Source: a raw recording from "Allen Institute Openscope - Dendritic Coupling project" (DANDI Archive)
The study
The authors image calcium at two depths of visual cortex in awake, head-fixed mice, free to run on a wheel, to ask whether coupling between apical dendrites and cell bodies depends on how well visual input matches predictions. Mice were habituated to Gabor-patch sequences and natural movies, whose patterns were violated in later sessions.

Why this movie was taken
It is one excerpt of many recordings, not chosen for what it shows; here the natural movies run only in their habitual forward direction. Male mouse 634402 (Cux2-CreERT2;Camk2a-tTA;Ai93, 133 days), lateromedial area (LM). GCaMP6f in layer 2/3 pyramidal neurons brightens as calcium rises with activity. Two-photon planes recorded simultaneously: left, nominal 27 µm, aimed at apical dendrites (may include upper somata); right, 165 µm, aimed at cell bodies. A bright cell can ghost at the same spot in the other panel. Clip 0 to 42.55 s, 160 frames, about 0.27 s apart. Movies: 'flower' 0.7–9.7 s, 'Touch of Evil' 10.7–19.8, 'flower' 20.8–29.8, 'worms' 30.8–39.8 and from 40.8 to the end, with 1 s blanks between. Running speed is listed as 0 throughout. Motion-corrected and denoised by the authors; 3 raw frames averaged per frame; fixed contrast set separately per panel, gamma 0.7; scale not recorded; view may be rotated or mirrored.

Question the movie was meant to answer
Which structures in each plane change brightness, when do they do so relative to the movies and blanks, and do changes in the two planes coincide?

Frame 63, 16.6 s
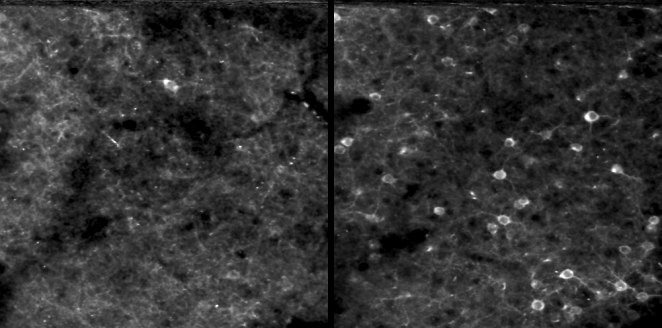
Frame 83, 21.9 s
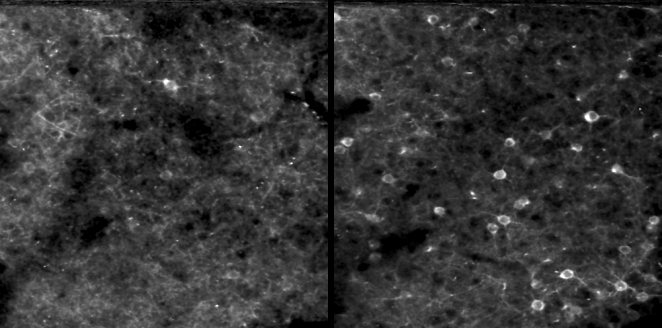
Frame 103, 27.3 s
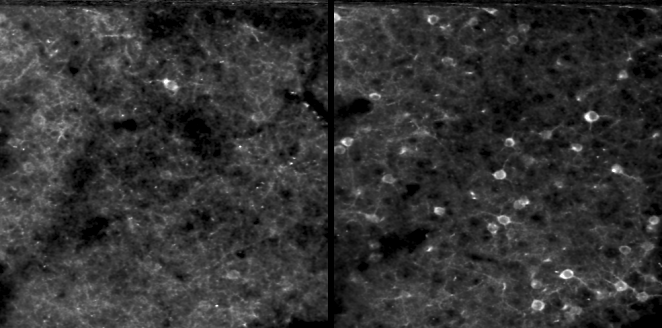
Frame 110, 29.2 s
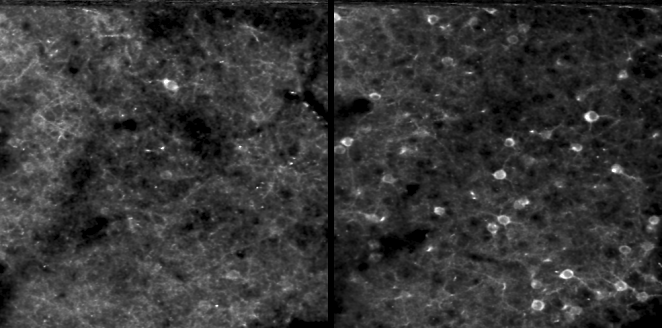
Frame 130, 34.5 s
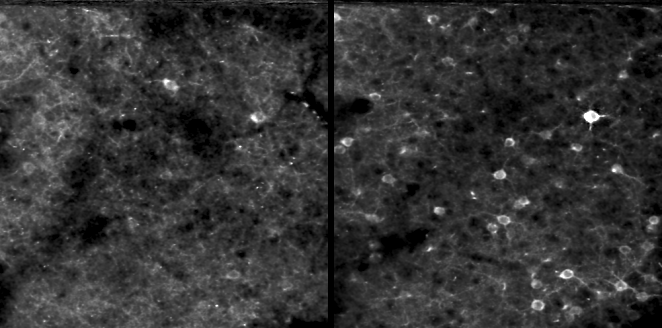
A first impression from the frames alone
An ordered three-step sequence repeats around two successive film endings. The pair flares at 19.0 s, the cluster soma at 19.5-19.8 s, and the forked dendrite rises steeply by about 20.6 s. The same order and nearly the same lags return at 28.9, 29.4-29.7 and 30.5 s. The forked dendrite fired only at the two film endings preceded by this soma burst, and stayed silent at the other two. The dendrite alone looked like an unreliable offset response; the sequence offers another reading, that a network or internal state started before the film ended. The structures lie apart and the soma has its own ghost, so leakage does not explain the order. Two repeats cannot exclude chance or a shared trial-time cue.

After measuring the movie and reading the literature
Repeated firing order likely reflects film-timed responses
In one mouse watching short films, three separate nerve-cell structures lit up in the same order around two of four film endings, but other structures also repeated in step with the ten-second film cycle, so the order most likely means that each responds at its own moment rather than that one triggers the next.

What could not be tested comes first. Whether the fork depends on the soma and pair needs the whole session, and the role of film or arousal needs the stimulus table and pupil. Neither was available, so cause and mechanism are untested.

The three-step order is real at two of four film endings in one clip. The superficial pair and its distant deep neurite rise first, the lower soma of the deep cluster about 0.6 s later, and the forked dendrite about 1.1 s after that, near 19-21 s and again near 29-31 s. Lags agree within 0.05 s and each structure recurs after about 9.9 s. Changes are large (dF/F 0.3-0.7). Three-frame averaging, denoising, motion (at most 0.05 px) and leakage cannot plausibly produce repeats ten seconds apart. The short excerpt does limit the count to two.

The suggested internal-state meaning is not supported. Only 2 of the soma's 4 bursts precede a fork event, and matching 2 of 4 endings has a one-in-six chance. Other structures keep the same beat: after removing duplicates, 15 of 72 structures repeat at whole film cycles against 4.2 expected, and 12 of 68 against 4.0 once the trio and its partners are left out. The same test gives 25 of 70 against 5.1 and 13 of 45 against 2.4 in two other film movies, 3 of 27 against 0.6 in a third, and 4 of 84 against 6.6 in the same mouse viewing Gabors. When each structure keeps its own place in the cycle, fixed lags follow without interaction.

Some results count against a stronger version of this reading. Ordered triples in this clip exceed chance only with the trio included (23 vs 1.4; without it 2 vs 0.7, not significant). Stricter duplicate removal also removes the triple excess at 106 d, and a first ordered-pair test found none. I therefore claim cycle-locking of a minority of structures, not a population-wide sequence.

What appears to be the same soma at 106 d fires mid-film in three of four trials and at none of four endings. Pair and fork were not found in that plane.

Film content or elapsed time remains undecided. Listed labels differ between the two occurrences, but predict no similarity anywhere (7 same-label pairs 0.086, 17 different-label pairs 0.094).

The nearest opened paper, PMC8397750, already shows sparse, precisely timed, variable-gain episodes to natural movies in V1 layer 2/3. What is left is an LM instance including a dendrite that rises 0.65 s after film end, compatible with an unreliable off-response. The dataset record reports nothing on this, and no source paper was found.

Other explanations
1. Internal network state starting before film end, with pair and soma leading the fork (about 12%). For: lags match in 2 of 2; fork at exactly the two endings with a late soma burst; triples in this clip depend on the trio. Against: 2 of 4 soma bursts are not followed by the fork; a match of 2 of 4 endings has a 1 in 6 chance; other structures share the cycle. Not excluded.
2. Chance plus selection of three from about 70 distinct structures (about 12%). For: two repeats, chosen after looking. Against: cycle repeats exceed chance with the trio removed (12 of 68 vs 4.0).
3. Slow arousal or vascular rhythm near 0.1 Hz (about 5%). Panel means carry only about 4-6% of power there and no cycle excess is seen under Gabors; pupil not available.
4. Leakage, motion, denoising or splicing (about 1%); checks argue against.

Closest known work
Nearest: PMC8397750 (opened at passages). Mouse V1 L2/3 cells respond to repeated natural movies in sparse short episodes, precise in time and variable in gain. Same: sparse, time-locked, unreliable events. Differs: V1 somata, identical clip repeated. Left as new: only an instance in LM that includes a superficial dendrite rising 0.65 s after film end.
- PMC10619982 (opened): visual-cortical cells have movie-fields at specific film segments, also when immobile. Differs: spikes, V1 and AM-PM.
- PMC10849505 (opened): V1 L2/3 shows temporally specific activity in the gray period between learned sequences. Differs: gratings, somata.
- PMC8376248 (opened): L2/3 ensembles and seqNMF sequences within about 1 s windows. Differs: no film-end timing.
- PMC8397766 (abstract only): drift of natural-movie responses in V1.

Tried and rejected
- Triple counts without thorough duplicate removal (main 50 vs 6, 106 d 184 vs 18, 656228 76 vs 2, Gabor 2 vs 2) were inflated by neighbours and pieces of one structure; replaced by a check. Likewise the 'nine structures' between films 2 and 3 reduce to six after merging, three of them the trio.
- The strictest duplicate rule (any r>0.5) cut the main clip from 122 to 39 structures, because slow shared drift counts as similarity; reported but not preferred.
- The 29.6 s soma event being a neighbouring cell: centroids agree within about 1 px, rejected.
- Mistimed film boundaries: at 106 d the repeats fit listed times, not adopted.
- Listed film identity as cause: labels predict no similarity.

